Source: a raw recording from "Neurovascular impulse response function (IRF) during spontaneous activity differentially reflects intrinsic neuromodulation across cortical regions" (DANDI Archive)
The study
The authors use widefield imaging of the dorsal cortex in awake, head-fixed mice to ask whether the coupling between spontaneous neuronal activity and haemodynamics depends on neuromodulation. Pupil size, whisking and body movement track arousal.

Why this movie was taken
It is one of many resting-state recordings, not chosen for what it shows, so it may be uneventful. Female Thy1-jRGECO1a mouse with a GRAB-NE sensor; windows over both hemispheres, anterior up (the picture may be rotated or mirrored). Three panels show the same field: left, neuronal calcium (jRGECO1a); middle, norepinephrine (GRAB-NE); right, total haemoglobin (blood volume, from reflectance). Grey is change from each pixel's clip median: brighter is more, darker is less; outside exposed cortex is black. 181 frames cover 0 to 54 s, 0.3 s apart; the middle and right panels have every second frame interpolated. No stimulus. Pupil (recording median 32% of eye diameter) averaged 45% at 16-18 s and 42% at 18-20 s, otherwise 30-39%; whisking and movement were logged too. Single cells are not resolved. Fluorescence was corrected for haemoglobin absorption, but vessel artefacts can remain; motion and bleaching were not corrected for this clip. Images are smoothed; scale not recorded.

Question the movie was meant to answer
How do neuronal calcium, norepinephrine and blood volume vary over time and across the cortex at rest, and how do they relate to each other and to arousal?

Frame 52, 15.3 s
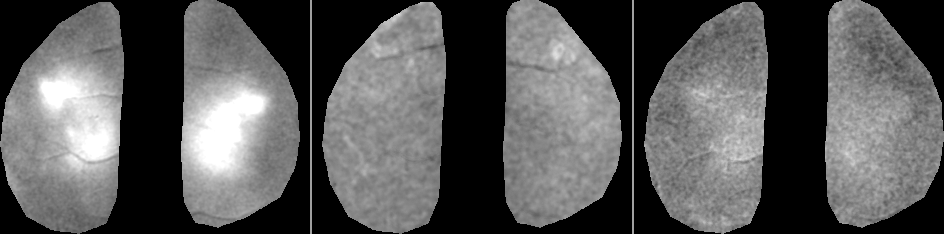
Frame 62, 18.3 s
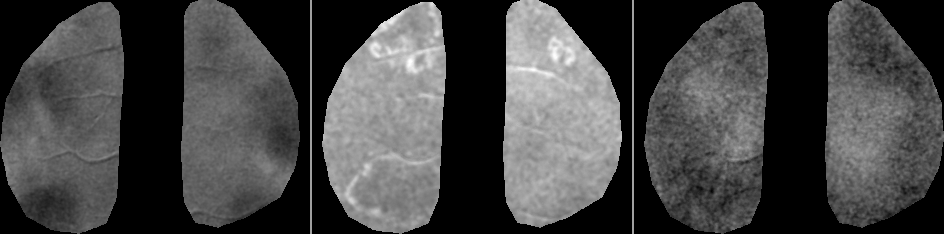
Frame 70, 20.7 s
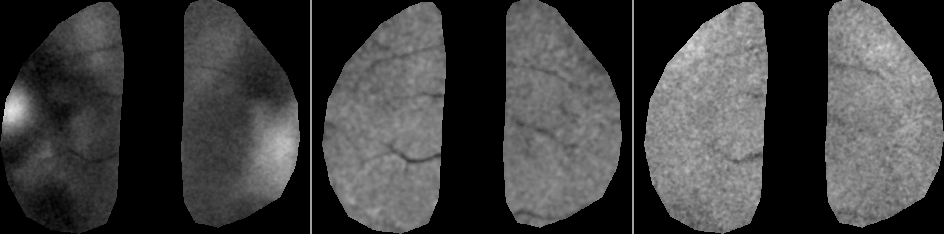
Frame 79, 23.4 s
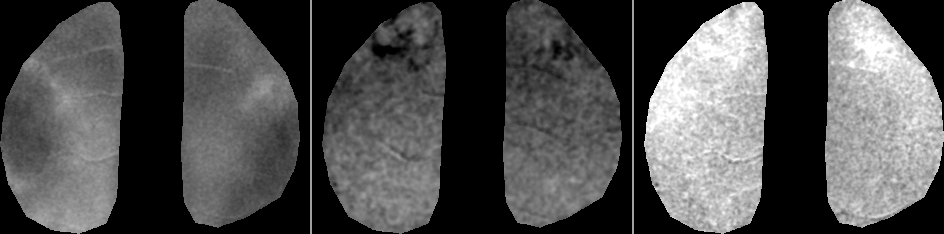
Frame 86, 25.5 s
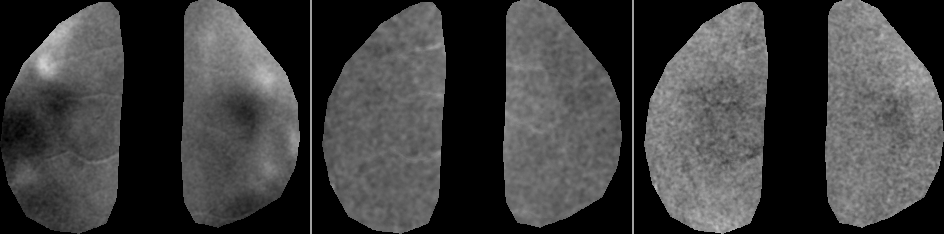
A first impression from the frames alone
Similar sensorimotor bursts end in local filling once and in draining later. Seen: the 12.9 s burst is followed by central filling (clear at 13.8 s) and the 15.3-16.2 s bursts by raised central blood volume at 16.8 s. After the 38.4, 42.9 and 49.8 s bursts, blood volume falls to troughs near 39.9, 44.4 and 52.2 s, deepest centrally. Summary measurements show field-wide haemoglobin falling 1-2 s after calcium here, opposite to the other recordings examined. Inference: prior vascular tone, norepinephrine or systemic pressure may change the sign of the net response. The later bursts are weaker and start with high blood volume, so a ceiling effect or different drive is possible.

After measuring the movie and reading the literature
Brief local filling within brain-wide blood-volume falls
In one 54-second recording of a resting mouse, all six strong bursts of sensorimotor activity were followed about one second later by more blood in the active area than in the rest of cortex, though barely so for two of them, while blood volume fell across the whole cortex, so the apparent switch from filling to draining mostly reflects the size of that shared fall.

Two results went against the lead, and one against my own first draft. First, the contrast between 'filling' and 'draining' is one of degree: about 2 s after the peak, central blood volume was below its pre-burst value after six of six bursts, from -0.03 to -1.67 uM. The early filling is real but brief, and stands out because the rest of cortex was falling. Second, the later troughs are not local. The rest of cortex fell by 1.62, 1.89 and 1.62 uM against 1.89, 2.02 and 1.91 in the centre, and four burst-free falls emphasise the centre at least as strongly (ratios 1.14-1.27 against 1.06-1.17). Third, I had treated the global falls as largely independent of bursts. They followed six of six bursts and exceeded all circular shifts, so a burst-linked global fall remains open, although similar falls also occurred alone.

The local response did not clearly reverse. Relative to the rest of cortex, the active area rose at about 1 s after six of six bursts (mean +0.27 uM, above all shifts). Two rises, +0.05 and +0.03, are negligible, below prediction, and turn negative by 2 s, when only three of six remain positive. A kernel from either half of the clip predicts the other half on uninterpolated frames (r 0.85 and 0.98, null 0.39), peaking at 0.9 s. Much of the fit comes from the 12-20 s event; without that window the correlation is 0.28.

In five calcium movies the relative local rise appears in 19 of 22 bursts, but in only one of three in 16137899; the kernel beats its null in both halves in four of five movies. Net falls followed 15 of 22 bursts, only two of five in the same mouse's other run. The consistent fall is therefore a feature of this short excerpt.

What drives the global part is untested. Norepinephrine predicts it here (r 0.57, null 0.13) but in none of the other four movies, and much of the prediction is at short lags, where imperfect haemoglobin correction could contribute (mutant sensor -0.31 at zero lag). Blood pressure and receptor blockade were unavailable. Prior volume may reduce the local response, but 49.8 s began low and fell, whereas 12.9 s began high and stayed up.

The explanation is established: local plus larger global haemodynamics in awake mice (PMC4922613) and linear superposition on ongoing fluctuations (PMC3488699). The source abstract already joins calcium and norepinephrine; its full text was not found. This is an illustration of a known confound, in one clip.

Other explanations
1) Local coupling reverses with state (the lead): kernels positive in both halves (cross-half sums 0.30, 0.26), 49.8 s gave +0.40. For it: 38.4 and 42.9 s are slightly negative at 2 s. p 0.08.
2) Ceiling or prior tone: 38.4 and 42.9 s started at positive HbT and had tiny local rises; but 49.8 s began low and still fell, 12.9 s began high and stayed up. Not matched statistically (six bursts). p 0.15 as a sizeable contributor.
3) Burst-linked cortex-wide constriction or systemic pressure: strengthened by 6 of 6 falls beyond shifts; weakened by burst-free falls, few quasi-periodic cycles and 9 of 16 net falls in the other movies. It is one form of the global part, not an alternative to superposition. p 0.45.
4) Artefact (motion at 15.9-16.8 s; haemoglobin residue in GRAB or calcium; aliasing at 0.6 s sampling): p 0.1 for the troughs. Excluding HbT between 12 and about 20 s weakens the local calcium-HbT correlation to 0.28 at 0.9 s, against -0.08 at 0 s, so the largest event carries much of the fit.
Blood pressure, adrenergic blockade and matched bursts over the full 600 s runs could not be tested.

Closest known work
PMC4922613 (opened, passages) is nearest: awake mouse visual cortex, haemodynamics as a local stimulus-driven part plus a larger global part that correlates with pupil. Same decomposition; differs in visual stimuli and no calcium or NE.
PMC3488699 (opened, passages): anaesthetised rodents, evoked HbT differs with phase of ongoing fluctuation by linear superposition and becomes alike after subtracting no-stimulus trials. Same explanation; differs in anaesthesia and whisker stimuli.
PMC12715225 (not opened): vasomotion versus spontaneous coupling in anaesthetised rats.
PMC11931294 (not opened): early venous decrease at locomotion.
Left as new: only an illustration with spontaneous calcium bursts in this clip.

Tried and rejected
Local sign flip; ceiling as sole cause; burst-specific central draining; calcium alone as predictor of global HbT (r 0.23, null 0.20). My first draft treated the global falls as largely independent of bursts: a check went against that and it is withdrawn. Also withdrawn: that NE generally predicts global HbT (1 of 5 movies). Panel offsets in a check were wrong and redone in a check. In-sample r 0.98 not relied on. HbT spectrum is broad, so no single oscillator is claimed. Reference choice: a far reference region gave r 0.83 and 0.97. Adding NE to calcium did not beat NE alone in the main clip.
Could processing have made it? Median subtraction cannot change rises or falls. Interpolation is excluded for the kernel (real frames only). Averaging over a region defined from the 15-16 s bursts is addressed by a region from the opposite half (r 0.93, 0.85). Excerpting could matter: 54 s of 600 s, so 6 of 6 may be chance clustering.

